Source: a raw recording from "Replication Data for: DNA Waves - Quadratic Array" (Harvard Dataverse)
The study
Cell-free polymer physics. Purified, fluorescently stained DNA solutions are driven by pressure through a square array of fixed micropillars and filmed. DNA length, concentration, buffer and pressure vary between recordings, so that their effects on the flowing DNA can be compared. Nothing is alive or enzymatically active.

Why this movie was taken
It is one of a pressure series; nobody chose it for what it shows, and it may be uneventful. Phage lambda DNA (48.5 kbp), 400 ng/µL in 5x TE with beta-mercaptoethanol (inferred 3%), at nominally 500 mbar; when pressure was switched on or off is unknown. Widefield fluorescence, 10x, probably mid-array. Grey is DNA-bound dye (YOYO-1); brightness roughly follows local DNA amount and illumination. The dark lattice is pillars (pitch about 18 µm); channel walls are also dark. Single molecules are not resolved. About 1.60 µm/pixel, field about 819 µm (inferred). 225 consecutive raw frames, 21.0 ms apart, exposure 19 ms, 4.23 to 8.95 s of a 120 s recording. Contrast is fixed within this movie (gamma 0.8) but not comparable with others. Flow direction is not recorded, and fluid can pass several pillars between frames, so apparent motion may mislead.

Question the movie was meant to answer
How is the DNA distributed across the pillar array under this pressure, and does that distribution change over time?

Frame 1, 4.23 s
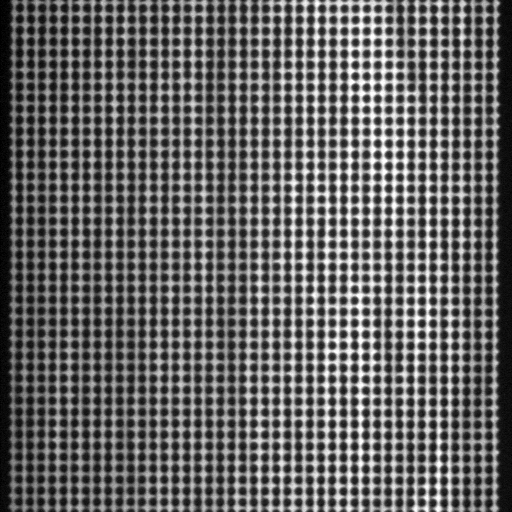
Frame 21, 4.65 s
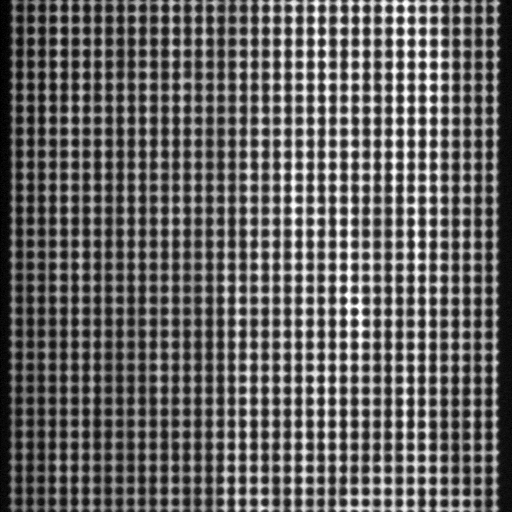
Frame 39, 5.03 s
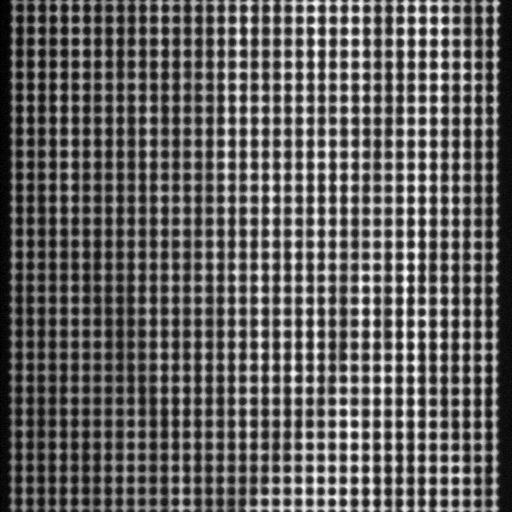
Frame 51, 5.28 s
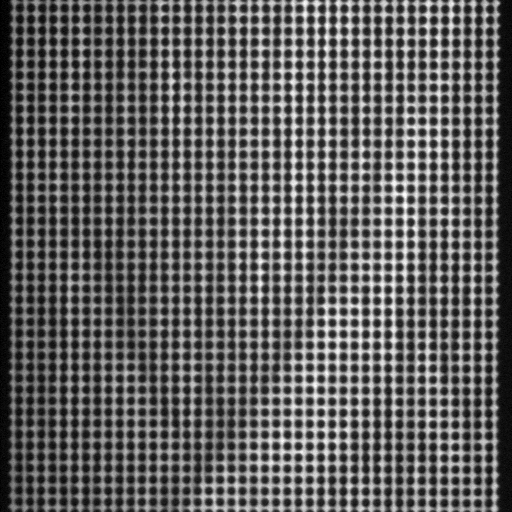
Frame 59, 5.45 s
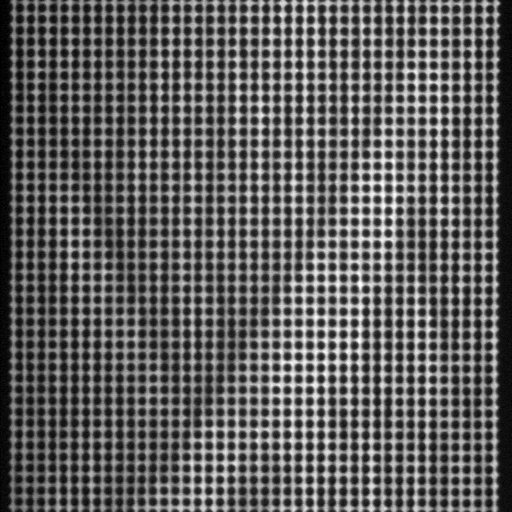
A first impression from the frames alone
A ripple of about three cycles per second runs down the array, against the streaks and bands, with neighbouring lanes in opposite phase. Measured in my earlier notes on the full frame sequence and not readable from the contact sheets: crests run down at about 1 mm/s, lanes alternate, the ripple weakens inside bands, and it is present at 150 but not 100 mbar. These values imply a wavelength of roughly 0.33 mm, about 18 pillars. If streaks at 2.5 to 3 mm/s mark the fluid, the ripple moves upstream through it at about 3.5 to 4 mm/s. Inference: each swinging pocket could set the phase of its upstream neighbour, a collective mode separate from the bands and perhaps their precursor. Lamp flicker or rolling-shutter beating would not alternate lane by lane. Temporal aliasing is not fully excluded at 21 ms sampling, although the 19 ms exposure would weaken fast signals.

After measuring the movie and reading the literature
Swinging DNA pockets form an upstream-running ripple
In a DNA solution pushed through a grid of tiny pillars, the DNA between successive pillars swings left and right about three times a second, roughly opposite to its side neighbours, and the pattern runs against the flow; what drives it, and whether it leads to the larger bands, is untested.

The pattern is real; its cause is not settled. In this square pillar array a little DNA solution sits in each gap between one pillar and the next along the flow. At 500 mbar that pocket swings: its left and right halves brighten in turn. In the dim half of frames 1-45 it swings at 2.65 Hz and neighbouring columns swing roughly oppositely (89% of pairs anticorrelated). Down a column each pocket lags the one above, so crests run down at about 0.97 mm/s with a wavelength near 0.37 mm, while streaks in the lanes run up at 2.8 mm/s. Scrambling the rows' timing removes the direction (largest of 200 surrogates 2.3, real 29.7).

Over whole movies, phase runs upstream in 41, 43 and 43 of 43 columns at 150, 400 and 500 mbar, and 42 of 42 neighbouring pairs are nearer antiphase than phase in each. At 750 mbar this holds only near one side (columns 0-9); across the array just 9 of 42 pairs are antiphase. At 100 mbar it is absent, although a much weaker ripple would have shown. There is one excerpt of 4.7-9.5 s per pressure, so the pressure range is provisional.

Could the recording create it? Exposure blur would leave at most 17% of a 45 Hz signal. Lane phase between pillars shows no hidden full turn at 400 and 500 mbar. Pillar sway is ten times too small. Pair-averaging at 100 mbar does not explain the absence: the 150 mbar ripple survives it. A fixed gamma cannot alternate columns. Widefield imaging sums over depth, so stacked vortices cannot be separated and the swing is of brightness, not measured flow.

Does each pocket set its upstream neighbour? Unknown. Downstream neighbours predict a pocket better and irregularities travel upstream, but surrogates with the same spectrum do both. Only the strength of shared irregularity exceeds them, which favours coupling but not direction. Elastic stress is inferred from the literature. Band precursor is unshown: pockets locked in one tilt swing less at 500 mbar, but brightness shows no such link.

The nearest paper I opened, PMC10893274, describes left-right switching and vortex-pair cycles in the same kind of array, with downstream coupling in a sparse one. What remains new is the column alternation, the upstream phase and their numbers. The source paper could not be opened, so novelty is provisional. Fast filming at 100-300 mbar while perturbing one pocket would test direction of cause.

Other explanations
1. Temporal aliasing (under 3%). 16-37 samples per cycle; a 44.8 Hz original would be blurred to 17% and a 50.4 Hz one to 4%, needing about 70% rms true swings or more; rising frequency opposes the 47.6-minus-f alias. Decimation gave the same peak but cannot exclude a 45 Hz original.

2. Lattice (wagon-wheel) aliasing, a slow downstream handover of nearly one period per pillar (about 8%). Lane phase sampled every 1/8 pitch at 400 and 500 mbar changes by tens of degrees and returns, with no full turn. Weaker at 150 mbar, where lane coherence is only 0.03-0.18. The pocket-to-pocket phase itself is defined only once per pitch.

3. Pillars swaying (under 3%). Fitted pillar shift 0.03 px against 0.5 px needed; response at pillar rows about 10 times smaller.

4. Lamp, shutter or drift (under 1%): cannot alternate by column or reverse within one gap.

5. Self-paced pockets with a phase gradient, not handing on timing (about 40%). Not excluded: spectrum surrogates reproduce the direction of both timing tests. The greater strength of shared irregularity favours coupling, but not its direction.

6. A convectively supported wave with upstream phase but downstream energy transport (about 20%, overlapping 5). The amplitude envelope at 400 mbar drifts slightly with the flow at 8-12 rows.

7. Ordinary bands seen in gaps (about 3%): bands are in phase laterally and move up.

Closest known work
NEAREST, opened: PMC10893274 (most of the text). Same: square array, lambda DNA, left-right switching, cyclic vortex pairs, frequency rising with flow. Differs: coupling along the flow is a shed blob triggering DOWNSTREAM vortices (sparse array); Fig. 2 kymographs run across the channel; 'interfering counter-propagating waves' is offered only as a possible source of time-averaged patterns. It cites Qin et al. for an elastic wave propagating upstream from a cylinder (original not opened) and Shi et al. for one pillar's downstream instability affecting the next pillar's upstream one. LEFT AS NEW: near-antiphase between columns, upstream-running phase, and the measured frequency, wavelength and pressure range.

PMC10603618 (opened, key parts): triangular pillars, vortex pairs, about 1 Hz peak per pillar; calls pillar-scale synchronisation 'a central question'.

PMC6368571 (opened, passages): elastic waves between two obstacles with cross-stream vortex oscillation; no lattice.

PMC9709659 (not opened, abstract opening): asymmetric micellar flow past one cylinder.

PMC6203773 (not opened, abstract): alternating vortices in pillar arrays, but of swimming bacteria.

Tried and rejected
Predictive (Granger-style) asymmetry as evidence of cause: rejected, same-spectrum surrogates give it. Travel of timing irregularities as evidence of cause: direction rejected, surrogates give it; strength alone exceeds them. That test does recover known directions in synthetic waves (16/16 up, 16/16 down; common 4/7/5). At 750 mbar irregularities move downstream in 29 of 43 columns. Pooled jitter at 150 mbar had scattered lags. Envelope correlation as group velocity: inconclusive. Local brightness as band membership: no relation at 500 mbar, slightly positive at 400 (r = 0.21); locked tilt is partly circular, both come from D. At 150 mbar ripple does not depend on locked tilt. Dispersion ridge nearly flat, no usable slope. Streak speed at 750 mbar failed.

